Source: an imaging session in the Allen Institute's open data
# VIP cells carry the picture through blank gaps in a mouse that brakes on time and licks late

VIP interneurons in visual cortex are usually described as carriers of general news: the animal is running, something is new, something expected has failed to appear. The 30 cells in this session carried such news, but they also carried something specific. Most held a standing level of activity that depended on which of eight photographs was being repeated. The pattern persisted while the screen was blank. It began to switch with the first showing of a new picture, and took seconds to reach full strength.

The mouse supplied a second surprise. Her score suggests that she failed the task, yet her feet show that she saw most of the changes and was simply slow to lick. Her near misses allow the effect of stopping to be separated from the effect of reward. And the strongest sustained VIP activity of the session came after the task, lasting for one showing of a looping film.

## The circuit and the experiment

VIP cells are inhibitory neurons, named for the vasoactive intestinal peptide they make. Other work has shown that they mainly inhibit somatostatin interneurons, which in turn inhibit the dendrites of excitatory cells. Active VIP cells can therefore release the local circuit from inhibition. Somatostatin cells inhibit them back, and high-contrast stimuli tend to suppress them (Millman and colleagues, eLife 2020).

A six-month-old female mouse, head-fixed on a running wheel, watched a photograph flash for a quarter of a second every 0.75 seconds, with grey in between. She earned water by licking within about 0.75 seconds of a change of picture; licking beforehand postponed the change. On 192 occasions a repeat was omitted. This was her sixth session with a picture set introduced after training. Five minutes of grey came before and after the hour-long task, and the session ended with ten showings of a 30-second film.

Calcium signals were imaged about 11 times a second, 160 to 275 micrometres deep, from 11 cells in primary visual cortex (V1), 11 in the lateromedial area (LM) and 8 in the anterolateral area (AL). Nineteen were clear cell bodies; the rest were faint, and some may be dendrites. Activity is given as brightness above rest, in units of each cell's standard deviation (SD) during the task. All measurements come from this one session. The mechanisms offered are interpretations, since no other cell type was recorded.

## The cells already treat these pictures as familiar

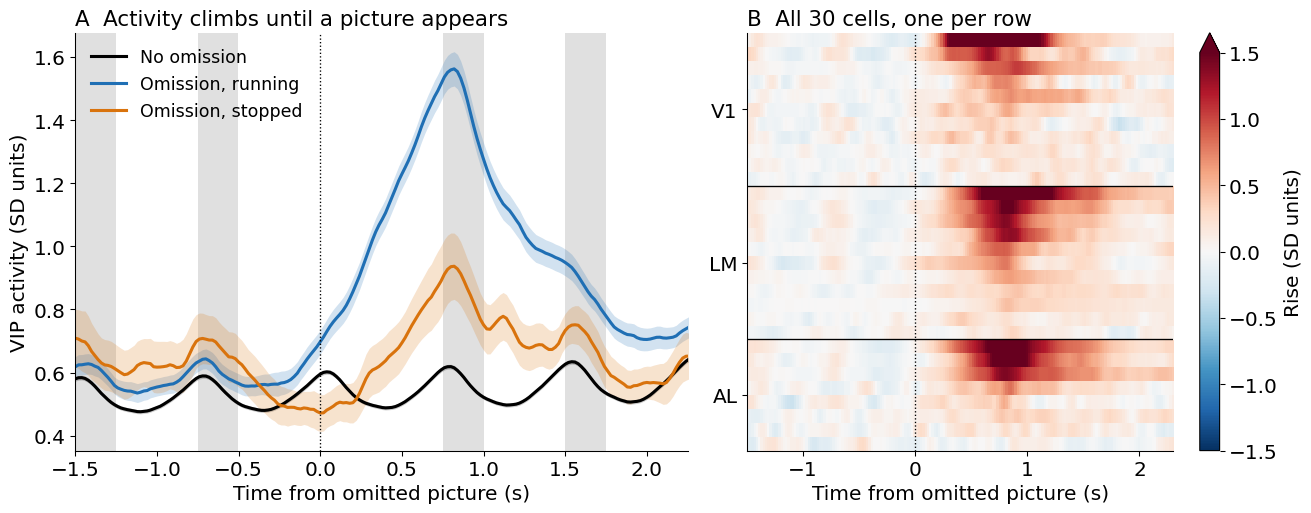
*VIP activity around an omitted picture. Grey bars mark pictures; the dotted line marks the missing one. Shading is the standard error.*

New pictures are known to drive VIP cells. Familiar ones suppress them, so that activity ramps up between flashes and through omissions (Garrett and colleagues, eLife 2020). By the sixth session these cells were firmly in the familiar mode. Of 22 cells that followed the flash rhythm, 18 peaked within 0.12 seconds of picture onset, having risen through the preceding grey. Only two or three cells were reliably excited by a change.

When a picture was omitted, 28 of the 30 cells kept climbing. The population peaked at 0.81 seconds, just as the next picture arrived, after a rise about seven times the ordinary swing. The three areas responded almost equally, although five cells supplied nearly half the total. The rise averaged 0.75 SD while the mouse ran and 0.33 SD while she stood, usually licking.

The climb began before the picture was due, grew more than twice as steep once it was overdue, and ended only when another appeared. The simplest mechanism is recovery from the inhibition imposed by each flash, steepening as cells pass their firing threshold, with no need for a detector of missing events. Spike recordings in this task have likewise found ramps that continue straight through omissions (Science Advances 2025, PMC12094227).

## Each picture sets its own standing level

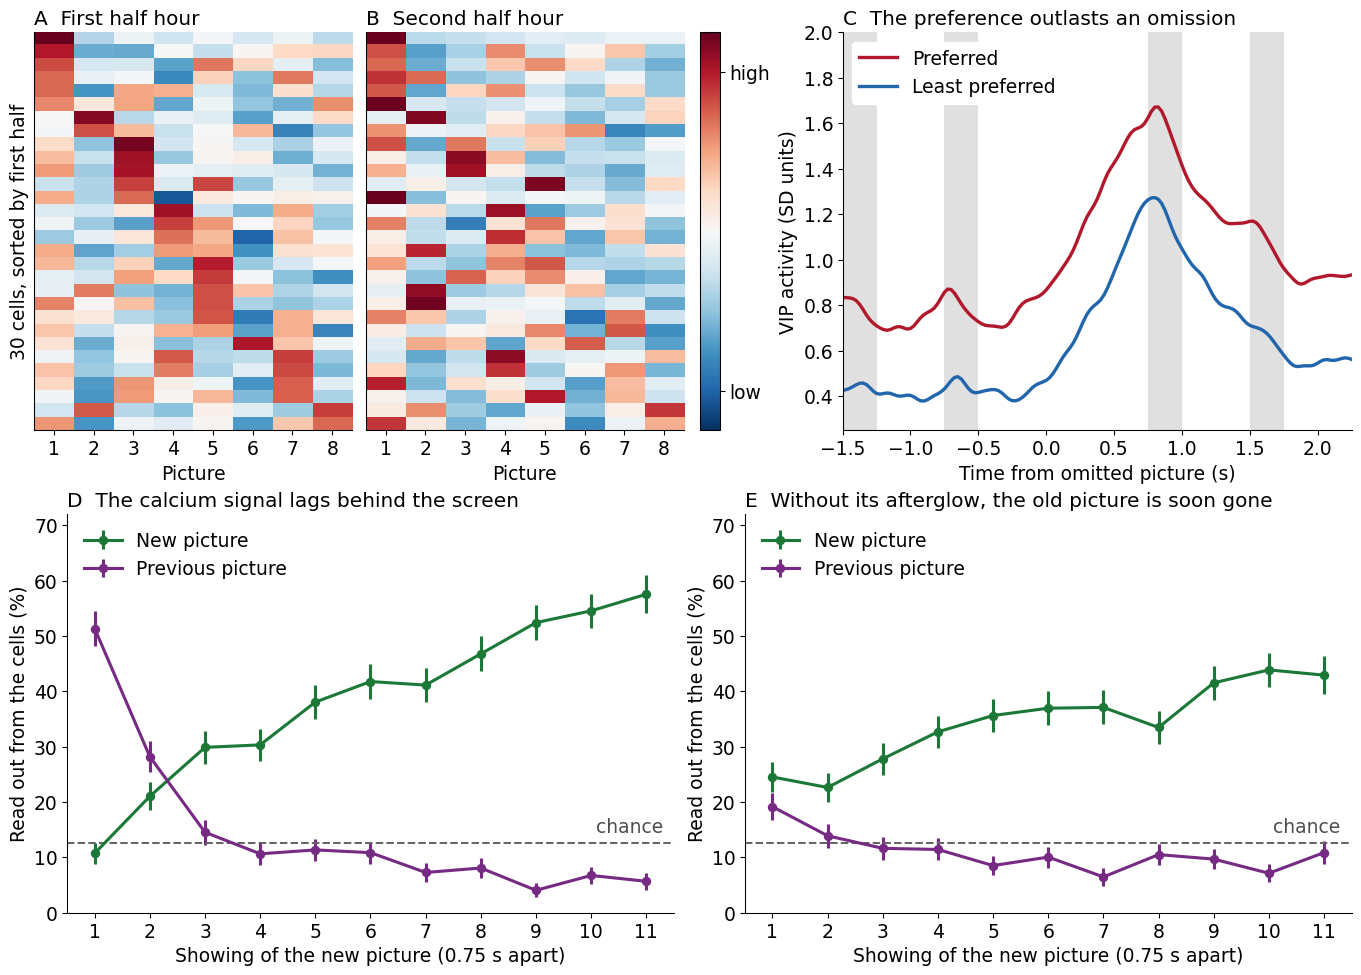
*A and B: each row is one cell's relative activity during the eight pictures. C: the 24 most selective cells during their two best and two worst pictures, chosen in the other half of the session; grey bars mark pictures. D: how often the population's calcium signal points to the new or the previous picture after a change. E: the same with the signal's estimated afterglow subtracted.*

Beneath the shared rhythm, 24 of the 30 cells distinguished the pictures: nine in V1, eight in LM and seven in AL. They averaged 0.88 SD during runs of their two preferred pictures and 0.39 SD during their two least preferred. That difference is about four times the population's flash-to-flash swing.

Most cells were only modestly selective. Picture identity explained a median of 6% of their variation from flash to flash, though it reached 43% in one V1 cell devoted to a single photograph. Nearly every picture was some cell's favourite, and one picture claimed nine cells.

The preferences lasted. Each cell's profile across the pictures in the first half hour resembled its profile in the second, with a median correlation of 0.75, against about zero for shuffled pictures. The single best picture was less dependable, staying the same in only 13 cells. Once a picture had been repeated a few times, a readout learned from one half hour named it correctly on 51% of flashes in the other. Chance is 12.5%.

Behaviour accounted for little of this. Running, licking, pupil, gaze and brain movement together identified the picture 24% of the time, but the cells still reached 47% with those influences removed. Stray light from the screen is also ruled out, because the cells reached 46% from the end of the grey gap alone.

The ordinary climb during the gap was twice as large after preferred pictures, 0.18 against 0.09 SD. So at least part of the preference is expressed after the picture has gone. A plausible source is the local excitatory and somatostatin cells, which respond differently to each picture and could leave each VIP cell with a different balance of lingering excitation and inhibition.

## A new picture overwrites the pattern, but a blank preserves it

During the first showing of a new picture and the gap after it, the calcium signal pointed to the previous picture 51% of the time and to the new one only 11%. That looks like memory, but calcium signals outlast spikes. The omission response halved in about 0.45 seconds once a picture cut it off, and the old pattern faded almost as fast. With an afterglow of that speed subtracted, the first showing already pointed to the new picture 25% of the time, twice chance, and to the previous one 19%. There is little sign that the cells hold on to a picture once another has replaced it.

The new pattern did take seconds to reach full strength. The calcium signal identified it 30% of the time on its third showing, 42% on its sixth and 58% on its eleventh. The mouse's stops, which quieten the cells, probably caused much of the delay: when she ran straight through a change, the third showing already gave 46%.

When no picture came, the pattern survived. Preferred and least preferred pictures were separated by about 0.4 SD just before an omission, and by as much at its end, more than a second after anything had been on the screen. Afterglow alone would have left about a third of that, and after a real change the old separation nearly halved over the same interval. The omission itself added the same amount to both, 0.78 and 0.79 SD. That large common rise did blur the pattern on single trials, lowering the readout from 41% to 25%.

Earlier analyses of this task reported that VIP omission responses contain no information about the missing picture (summarised in iScience 2025, PMC11787536). The added response here agrees with that. The information lies in the slow level underneath, which is easily lost: in the standard processed signal, where slow changes are subtracted, the ordinary readout fell from 51% to 24%. These cells seem to combine a general signal that the screen is empty with a specific aftereffect of the last picture on it. Whether the cortex uses that aftereffect as a memory is unknown.

## Activity falls when the mouse brakes

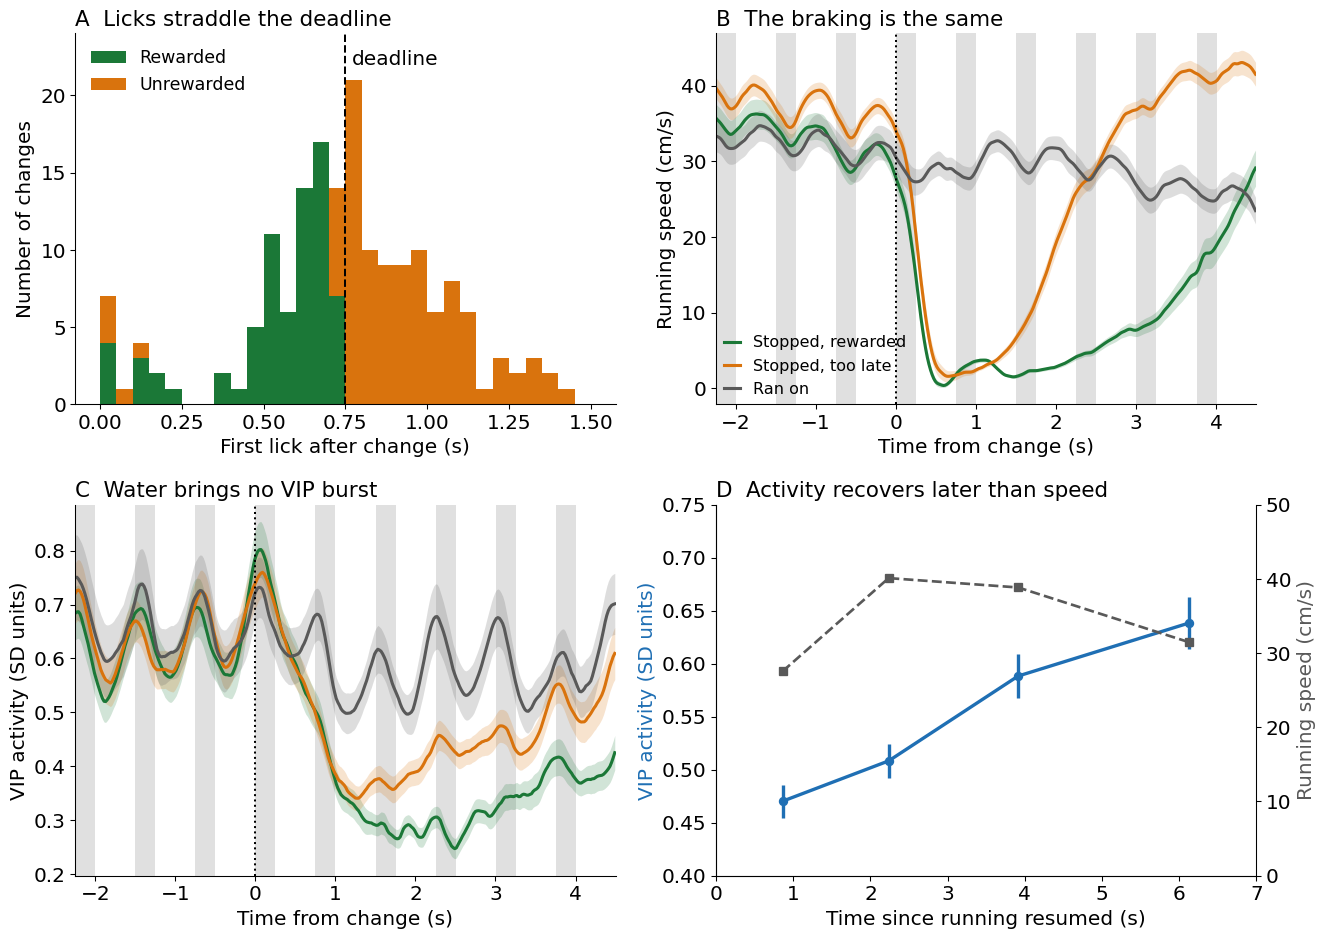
*A: timing of the first lick after a change. B and C: running and VIP activity for three outcomes; grey bars mark pictures. D: activity (blue) and speed (grey) as a new run proceeds.*

The mouse was rewarded on only 73 of 256 changes, or 29%, hardly better than her 9 responses to 36 sham changes in which the picture stayed the same. But 98 of her 183 misses were followed by a lick that came too late, within 1.5 seconds. Given that long, she licked after 69% of real changes and 33% of sham ones. She ran for 81% of the task and nearly always stopped before licking. Until she lost interest in the last minutes, 75% of the changes that found her running brought her to a halt within 0.75 seconds, against 14% of comparable repeats.

She was almost stationary 0.35 seconds after rewarded changes and 0.37 seconds after those she answered late. Her licks came at medians of 0.63 and 0.90 seconds. Success was decided mostly between stopping and licking.

When a change made her stop, activity fell by 0.28 SD within about a second, from a starting level of 0.66. Twenty-one cells fell reliably and one rose. A change that she ran through lowered activity by 0.09 SD, and a stop without a change lowered it by 0.13. With neither, activity crept up by 0.05. Picture and action therefore each contributed. Probably a fresh picture recruits stronger local inhibition just as stopping withdraws a movement-related drive.

Braking also shifted the brain sideways by up to about half a cell's width, and any accompanying shift in focus could mimic a response. That should dim some cells and brighten others, however. Cells that were slowly drifting into focus and cells drifting out fell alike, by 0.30 and 0.25 SD.

Two pictures, numbered 4 and 7 in the earlier figure, drew licks on only 56% of their changes while she was engaged, against 84% for the rest. They also evoked the most similar VIP patterns of any pair. One guess, which this recording cannot confirm, is that these two were carried over from her training set and that long familiarity still set them apart.

## Water brings no burst

Reward activates VIP cells across much of the cortex in mice learning an auditory task, with slower responses in visual cortex (eLife 2022, PMC9683790). Here rewarded and late answers shared the same kind of visual event and the same braking, and both included a lick. Only the first brought water.

No cell responded significantly more to a rewarded lick than to an unrewarded one. Between 0.75 and 1.5 seconds after the change, activity was 0.37 SD with water and 0.40 without. Over the next second and a half it was lower with water, 0.29 against 0.42 SD. Twelve cells showed that difference and one showed the opposite.

The later difference need not be a reward signal either. The mouse stayed to drink, resuming her run after about 3 seconds instead of 1.5, and the cells stayed quiet while she stood. One guess is that the reward response seen elsewhere belongs to early learning, and is absent or outweighed by stopping in a long-trained animal.

## The cells recover more slowly than the feet or the pupil

VIP cells are well known for their activation by running, but the task's 485 stops revealed a loose coupling. Speed was back to 40 centimetres per second about two seconds into a run. By then the pupil, which narrowed at stops, had made four-fifths of its recovery, and the cells only a third of theirs. Activity climbed from 0.47 SD at the start to 0.64 SD after five to eight seconds, when the mouse was already slowing. The cells were more active at moderate speeds than in sprints.

Their fluctuations over seconds correlated better with pupil diameter, at 0.35, than with speed, at 0.20, and led the pupil by about 0.3 seconds. Starting to run raised activity by only 0.04 SD during the task, when the pupil barely widened. On the later grey screen, where her stops lasted over three times as long, it raised activity by about 0.4 SD, and the pupil widened about six times as much. This fits a drive from arousal systems, perhaps acetylcholine, that brief working stops engage only weakly, though it leaves the slow recovery unexplained. The flashes may also have held the cells down, since activity roughly halved over the first two minutes of the task. Rapid eye movements shifted the population average by less than 0.02 SD.

The slow recovery might look like a growing urge to act, but it did not forecast action. Activity before answered and ignored changes did not differ reliably, at 0.67 and 0.59 SD, and it was unrelated to lick timing. Before stops that no change had prompted, it was if anything slightly lower than at comparable moments of continued running. The omission response also outlasted her interest. In the final six minutes, when she earned nothing, it was 0.57 SD against 0.68 for the whole task.

## The largest responses mark a change of situation

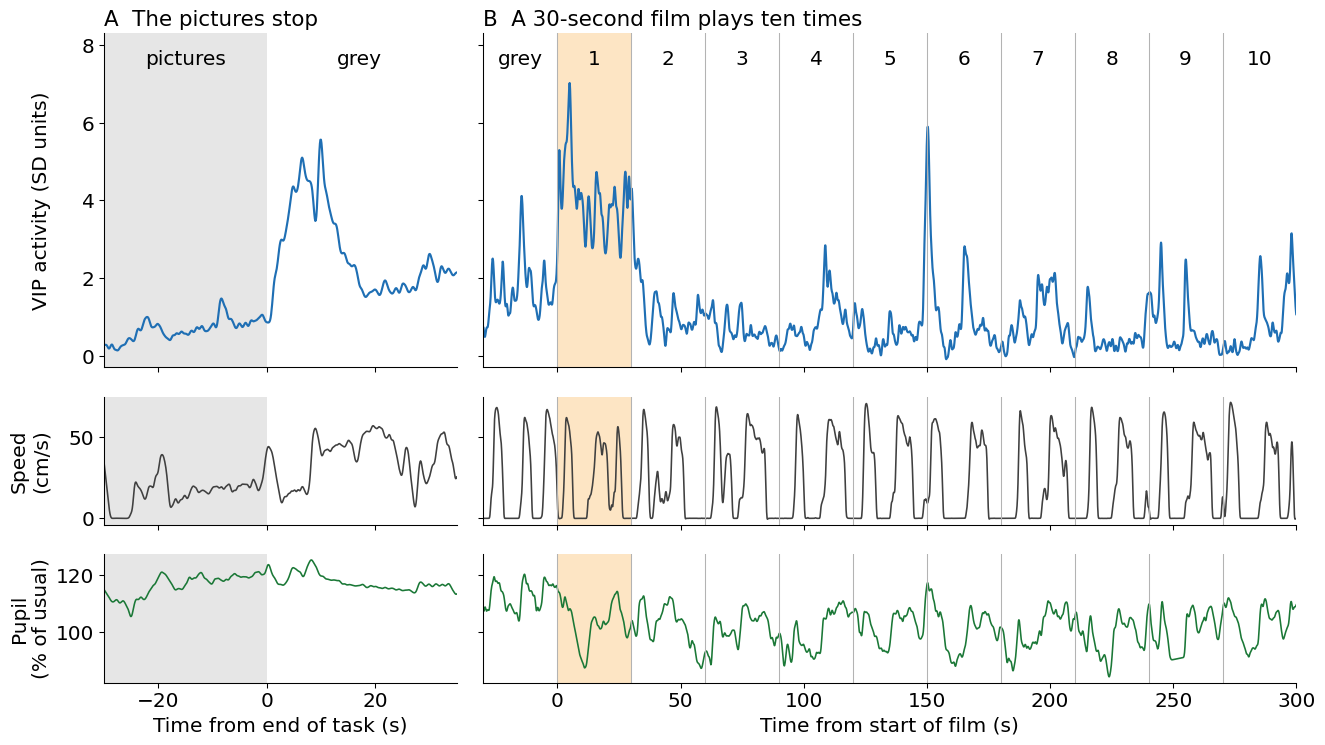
*Population activity, running and pupil diameter at the end of the task and during the film. Each transition happened once.*

When the flashes ended for good, 29 of the 30 cells rose. Activity went from 0.7 SD to 4.2 SD between three and eight seconds later, when speed was about the same as before. An average late omission, cut short by the next picture, peaked at only 1.4 SD. The surge began after about a second and peaked near ten seconds, just after she broke into a sprint. It then subsided although the screen stayed grey and she kept running. The overshoot could be a rebound from an hour of repeated inhibition, or an additional alerting input.

The film produced something stranger. Activity averaged 4.1 SD during its first showing and 0.8 SD over the other nine, and 29 cells were more active the first time. Five cells supplied half the difference, but the typical cell's signal was still about four times as large. The population remained at 3.8 SD during the last ten seconds of that showing. Five to fifteen seconds into the repeat it was at 0.9.

Mean speed was 21 centimetres per second in both the first and the later showings, and pupil diameter differed by about 3%. During the first showing the cells were equally active whether the mouse ran or stood. Those most excited by the film were not especially the ones most excited by omissions. They did tend to be the ones that surged when the task ended, with a rank correlation of 0.54.

It is tempting to conclude that one viewing switched the circuit from its novel mode to its familiar one. Because this film routinely ends these sessions, the novelty would be relative to the recent past. But this was a single event, and an alerting response that happened to last half a minute would look the same, as well as explaining why both transitions favoured the same cells. A brief burst of similar height also appeared around the start of the sixth showing.

## What the session can and cannot say

The focus apparently drifted during the recording, since resting brightness rose or fell more than twofold in 19 cells. Different cells seemed to dominate the opening and closing grey periods, but that apparent handover closely followed the drift. Slow changes in response size therefore cannot be read as learning. The sizes of the two late surges are approximate for the same reason, though brightening and dimming cells both showed them. The stable picture preferences emerged despite the drift, and the comparisons between neighbouring seconds are largely protected from it. The sample is too small to establish differences between areas or depths.

In this mouse, VIP cells were most active in the gaps between well-known pictures, several seconds into a run, and above all when the situation changed. During the task they were quietest just after she had detected a change and while she drank. If they release excitatory cells from inhibition as they do in other experiments, that release grows while the animal waits for the next picture, and its distribution across the circuit depends on the picture she has just seen.

